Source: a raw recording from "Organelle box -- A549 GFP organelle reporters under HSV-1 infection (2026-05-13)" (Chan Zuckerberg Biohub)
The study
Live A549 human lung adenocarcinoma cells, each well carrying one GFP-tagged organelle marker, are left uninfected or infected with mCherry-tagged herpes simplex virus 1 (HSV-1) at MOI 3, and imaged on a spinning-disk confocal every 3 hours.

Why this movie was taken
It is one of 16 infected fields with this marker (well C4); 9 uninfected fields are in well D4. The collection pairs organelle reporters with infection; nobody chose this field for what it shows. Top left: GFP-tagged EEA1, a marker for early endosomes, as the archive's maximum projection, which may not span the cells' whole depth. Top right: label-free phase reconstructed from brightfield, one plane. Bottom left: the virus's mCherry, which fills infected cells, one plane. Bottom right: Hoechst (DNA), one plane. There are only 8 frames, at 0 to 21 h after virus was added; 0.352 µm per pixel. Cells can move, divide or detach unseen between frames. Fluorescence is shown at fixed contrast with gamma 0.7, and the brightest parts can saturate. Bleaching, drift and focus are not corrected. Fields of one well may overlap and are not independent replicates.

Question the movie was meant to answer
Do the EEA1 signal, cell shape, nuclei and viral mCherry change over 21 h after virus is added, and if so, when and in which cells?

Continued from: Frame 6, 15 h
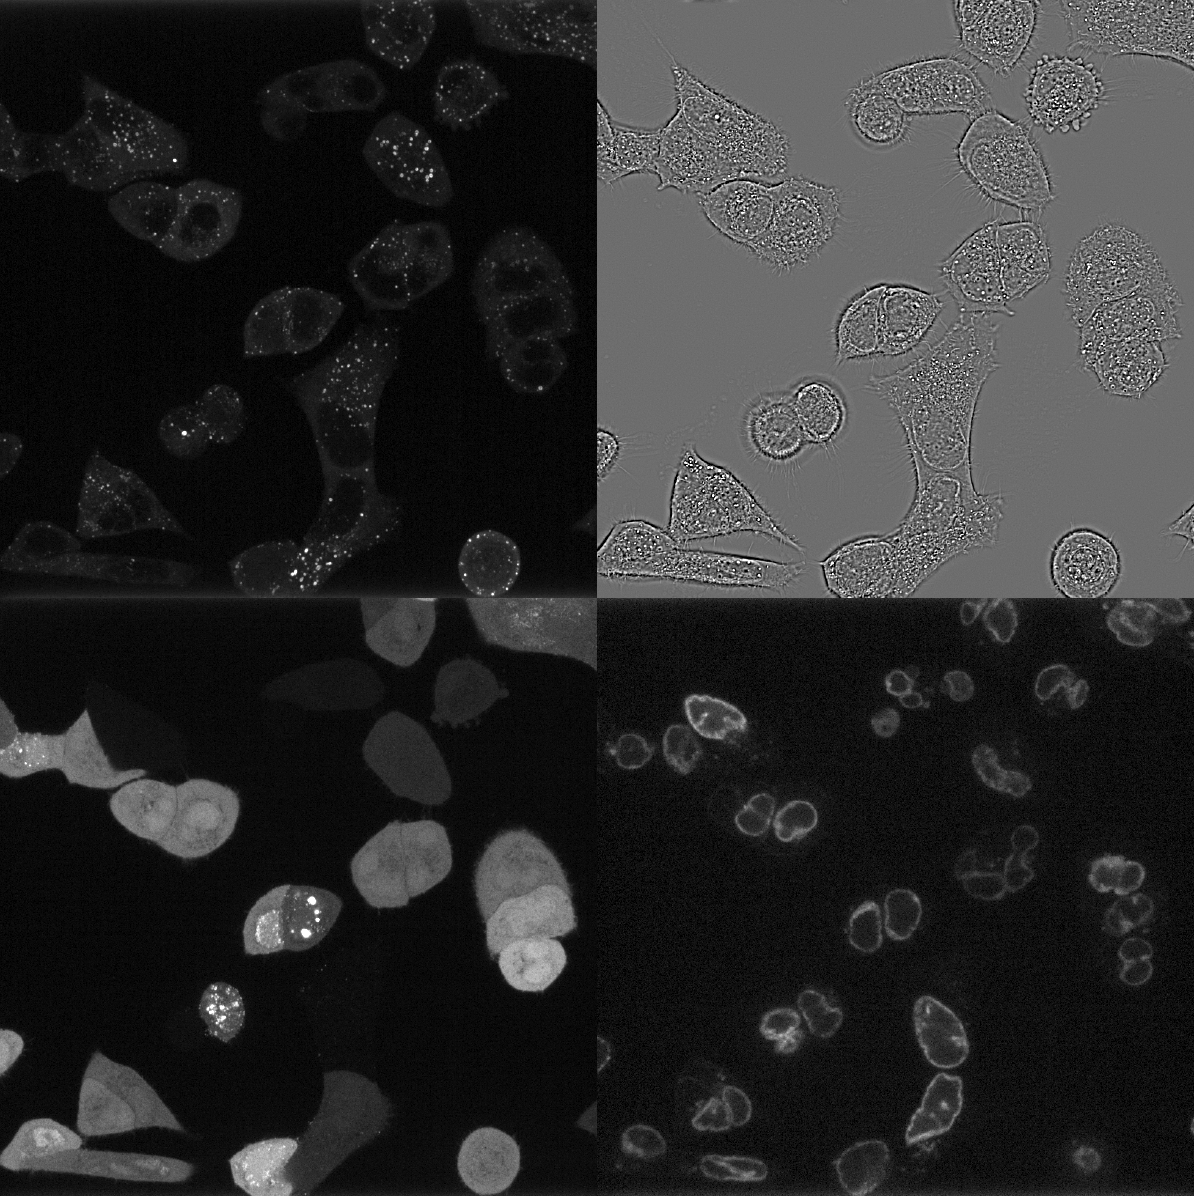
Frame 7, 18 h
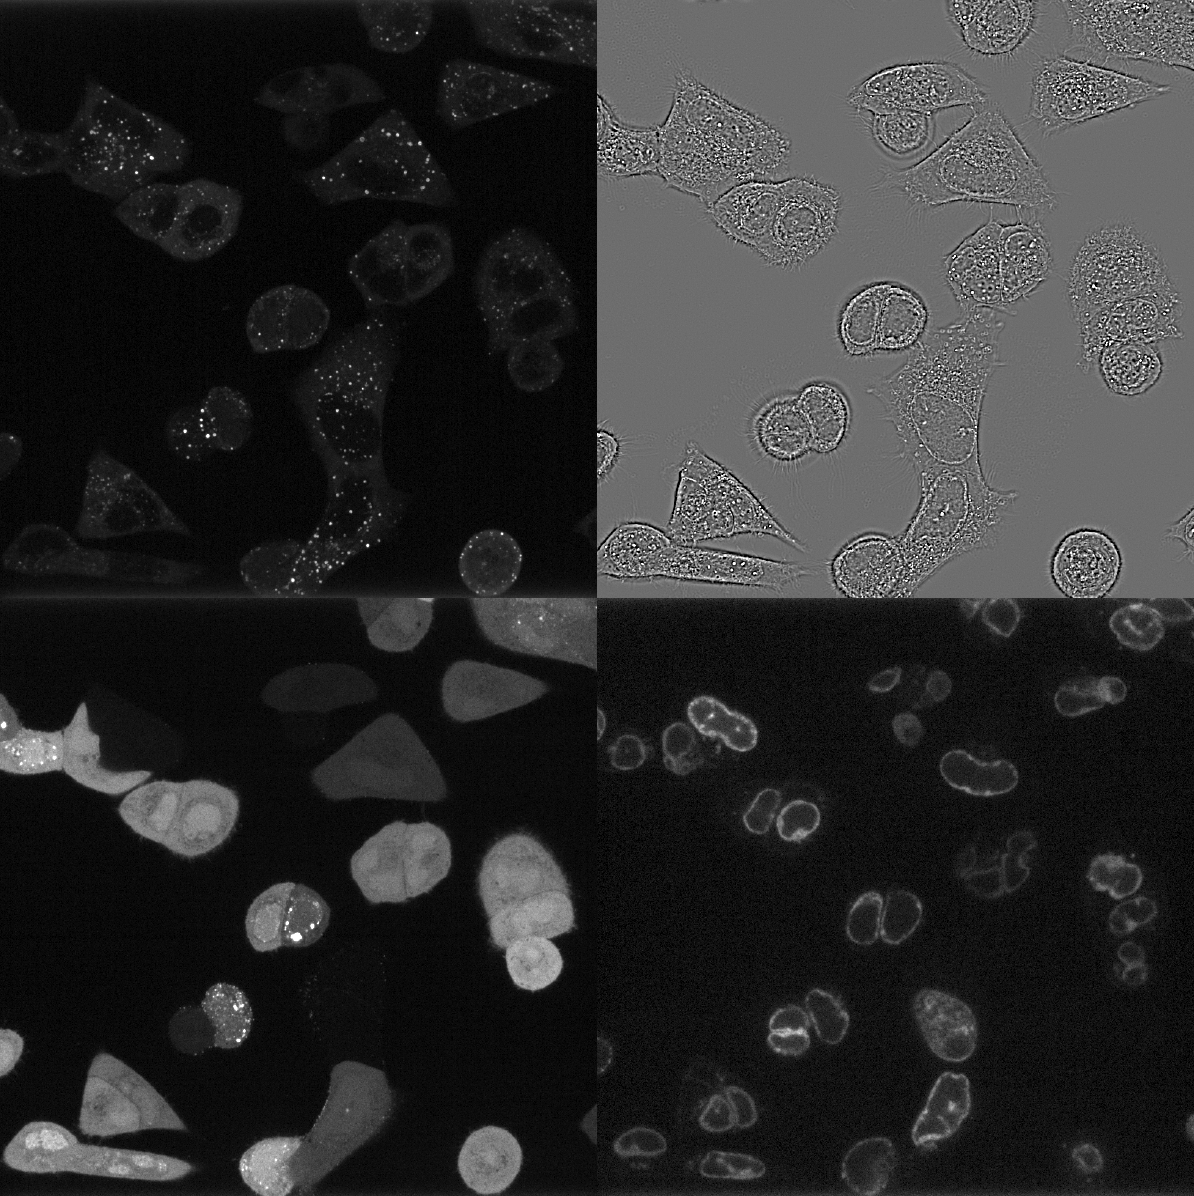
Late-infected cells are still remodelling their shape and adhesion as viral expression rises. The blebbing upper-right cell has spread into a smooth wedge with brighter mCherry, which argues against the early-death reading at 15 h and favours reversible cortical contraction. The oval upper-centre cell has also flattened into a triangle; its lobed nucleus is now a smooth, hollow bean, probably from expanding replication compartments, some 6 h after its mCherry became plain. Its EEA1 puncta are fewer and scattered, so the earlier enlargement may partly have been stacking or clustering in a thicker cell.

The central pair instead rounds up, its mCherry foci lining the inner margin of the right-hand nucleus, while the tapered cell's large foci have broken into smaller ones. The former dense-nucleus cell is now clearly positive.

The upper column cell takes a different course. Its nucleus has lost the 15 h rim and again looks evenly textured, while the adjoining nucleus keeps its rim, and its mCherry stays at a trace. Infection may be stalling there, although the single plane may now cut its nucleus elsewhere. Faint specks line its edges, possibly virus or debris from neighbours. It and the upper-left spread cell keep bright EEA1 puncta, while most strong expressers have few, linking loss of endosomal EEA1 to productive infection, though the former dense-nucleus cell keeps a few very bright ones.

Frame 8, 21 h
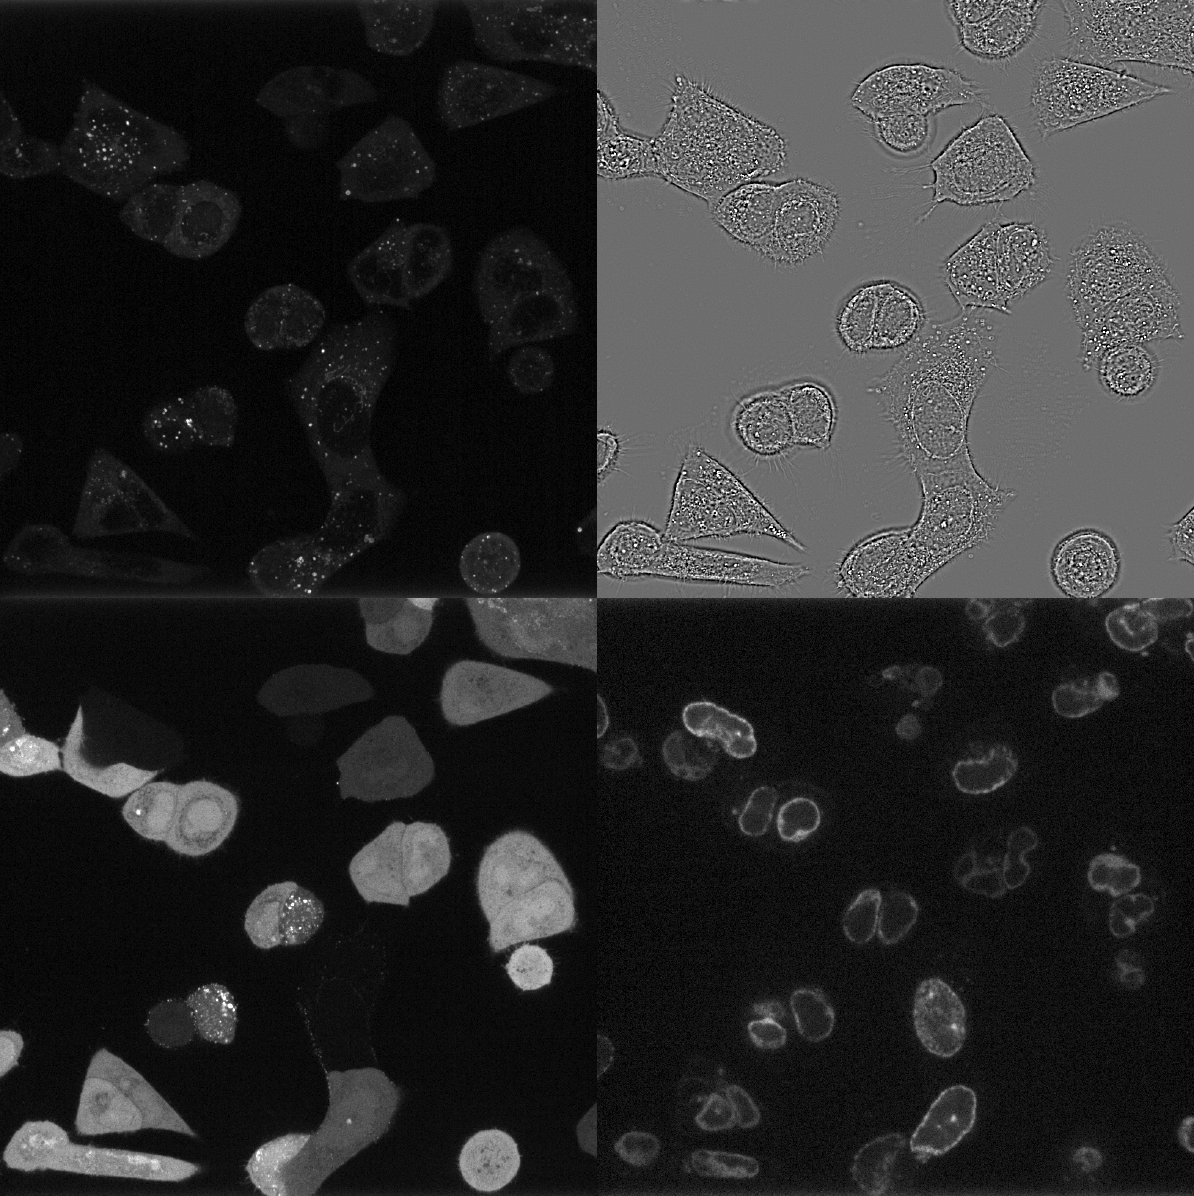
Infection has reached a late stage in which most cells persist but few change quickly. The triangular upper-centre cell contracts into a compact polygon, its area falling by about a fifth: its nucleus shortens and its EEA1 puncta become fewer and dimmer, while its mCherry brightens only slightly, no more than the contraction would concentrate it. Its 18 h spreading was therefore reversible. The small round cell in the right-hand cluster also loses about a third of its area with hardly any rise in mCherry brightness, so it is probably losing volume or rounding away from the imaged plane, perhaps before detachment or death.

In the right-hand cell of the central pair, the large intranuclear mCherry foci give way to smaller ones, probably reflecting dispersal or a different plane. Specks along the upper column cell's edges are more distinct while its interior stays nearly negative, favouring adherent virus or debris from neighbours.

That cell's EEA1 puncta have dimmed by about half, so endosomal decline does not simply follow reporter level. Uninfected fields hold their EEA1 puncta steady to this time, so bleaching is unlikely to be the reason. The upper-left spread cell keeps bright puncta and only weak mCherry despite its rimmed nucleus, so low reporter does not mean uninfected.

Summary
HSV-1 takes over these A549 cells asynchronously, while most stay attached. EEA1 is recruited to early endosomes by Rab5-GTP and PI3P; at 0 h it marks many puncta in flat, joined cells without viral mCherry. By 3 h several cells contract and contacts loosen, still without reporter. At 6 h mCherry fills a first set of compact cells whose chromatin has hollowed to a rim, probably because viral replication compartments push it outward, as in other HSV-1 infections [PMC6832731]. From 9 to 15 h expression rises and reaches more cells, including the lower column cell from 12 h. mCherry also marks areas inside some hollowed nuclei from 9 h. Shape changes go both ways: the column contracts at 9 h and respreads by 12 h; the blebbing upper-right cell at 15 h is a smooth wedge at 18 h. Overall the cells shrink from about 64% to 36% of the field. EEA1 puncta thin out steadily, yet persist in some cells. Probable mitoses occurred early, one with abnormal nuclear products.

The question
Largely yes, for this well. mCherry is absent at 0 and 3 h, detectable at 6 h and widespread from 12 to 21 h, with clear differences between cells. Nuclear rims are clear in the first expressers at 6 h and in most cells by 12 h. EEA1 puncta fall from about 75 to 51 per 1000 µm² of cell by 9 h and 28 by 21 h, and dim after 3 h; a second field of the well does the same. Three uninfected fields keep 78 to 90 puncta per 1000 µm² at steady brightness, spread over more of the field, and rarely show rims. Bleaching and imaging stress are therefore unlikely to explain the changes, and infection is the likely cause. Limits remain: one well of each kind, cell thickness and projection, and early shape changes in individual cells that precede detectable mCherry. Loss of puncta does not show whether the tether, the endosomes or GFP-EEA1 itself is lost.

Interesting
1. Only some cells make bright mCherry foci. They appear at 6 h; those in the tapered cell become few and large by 12 h and smaller by 18 h, while those in the right-hand central cell stay large until 18 h and are small by 21 h. In the central cell they lie inside the nucleus, which argues against lysosomal mCherry and favours viral assemblies or aggregates of a tagged viral protein, as seen with some capsid tags [PMC3432071]. Location is clear in one plane, identity is not. Test with capsid staining, z-stacks and faster imaging.

2. Chromatin and reporter do not follow one order. In the column cells and upper-left spread cell, rims or patches appear at 12 h with mCherry faint or a trace; in the oval cell mCherry is plain at 12 h but a clear rim comes only at 18 h. The upper column cell never exceeds a trace and loses its rim at 18 h. The reporter may lag viral DNA replication, or some infections may stall or abort; a changed focal plane could mimic the lost rim. Moderate confidence in the orders, low in the cause. Test with ICP4 and ICP8 staining, viral DNA FISH and a polymerase inhibitor.

3. Contraction and blebbing reverse in cells that later express more mCherry, suggesting temporary actomyosin activation rather than commitment to death. Reversal is clear, and uninfected fields show no general contraction, so a viral cause is likely but not shown cell by cell. Test with frequent imaging, myosin and caspase reporters and ROCK inhibition.

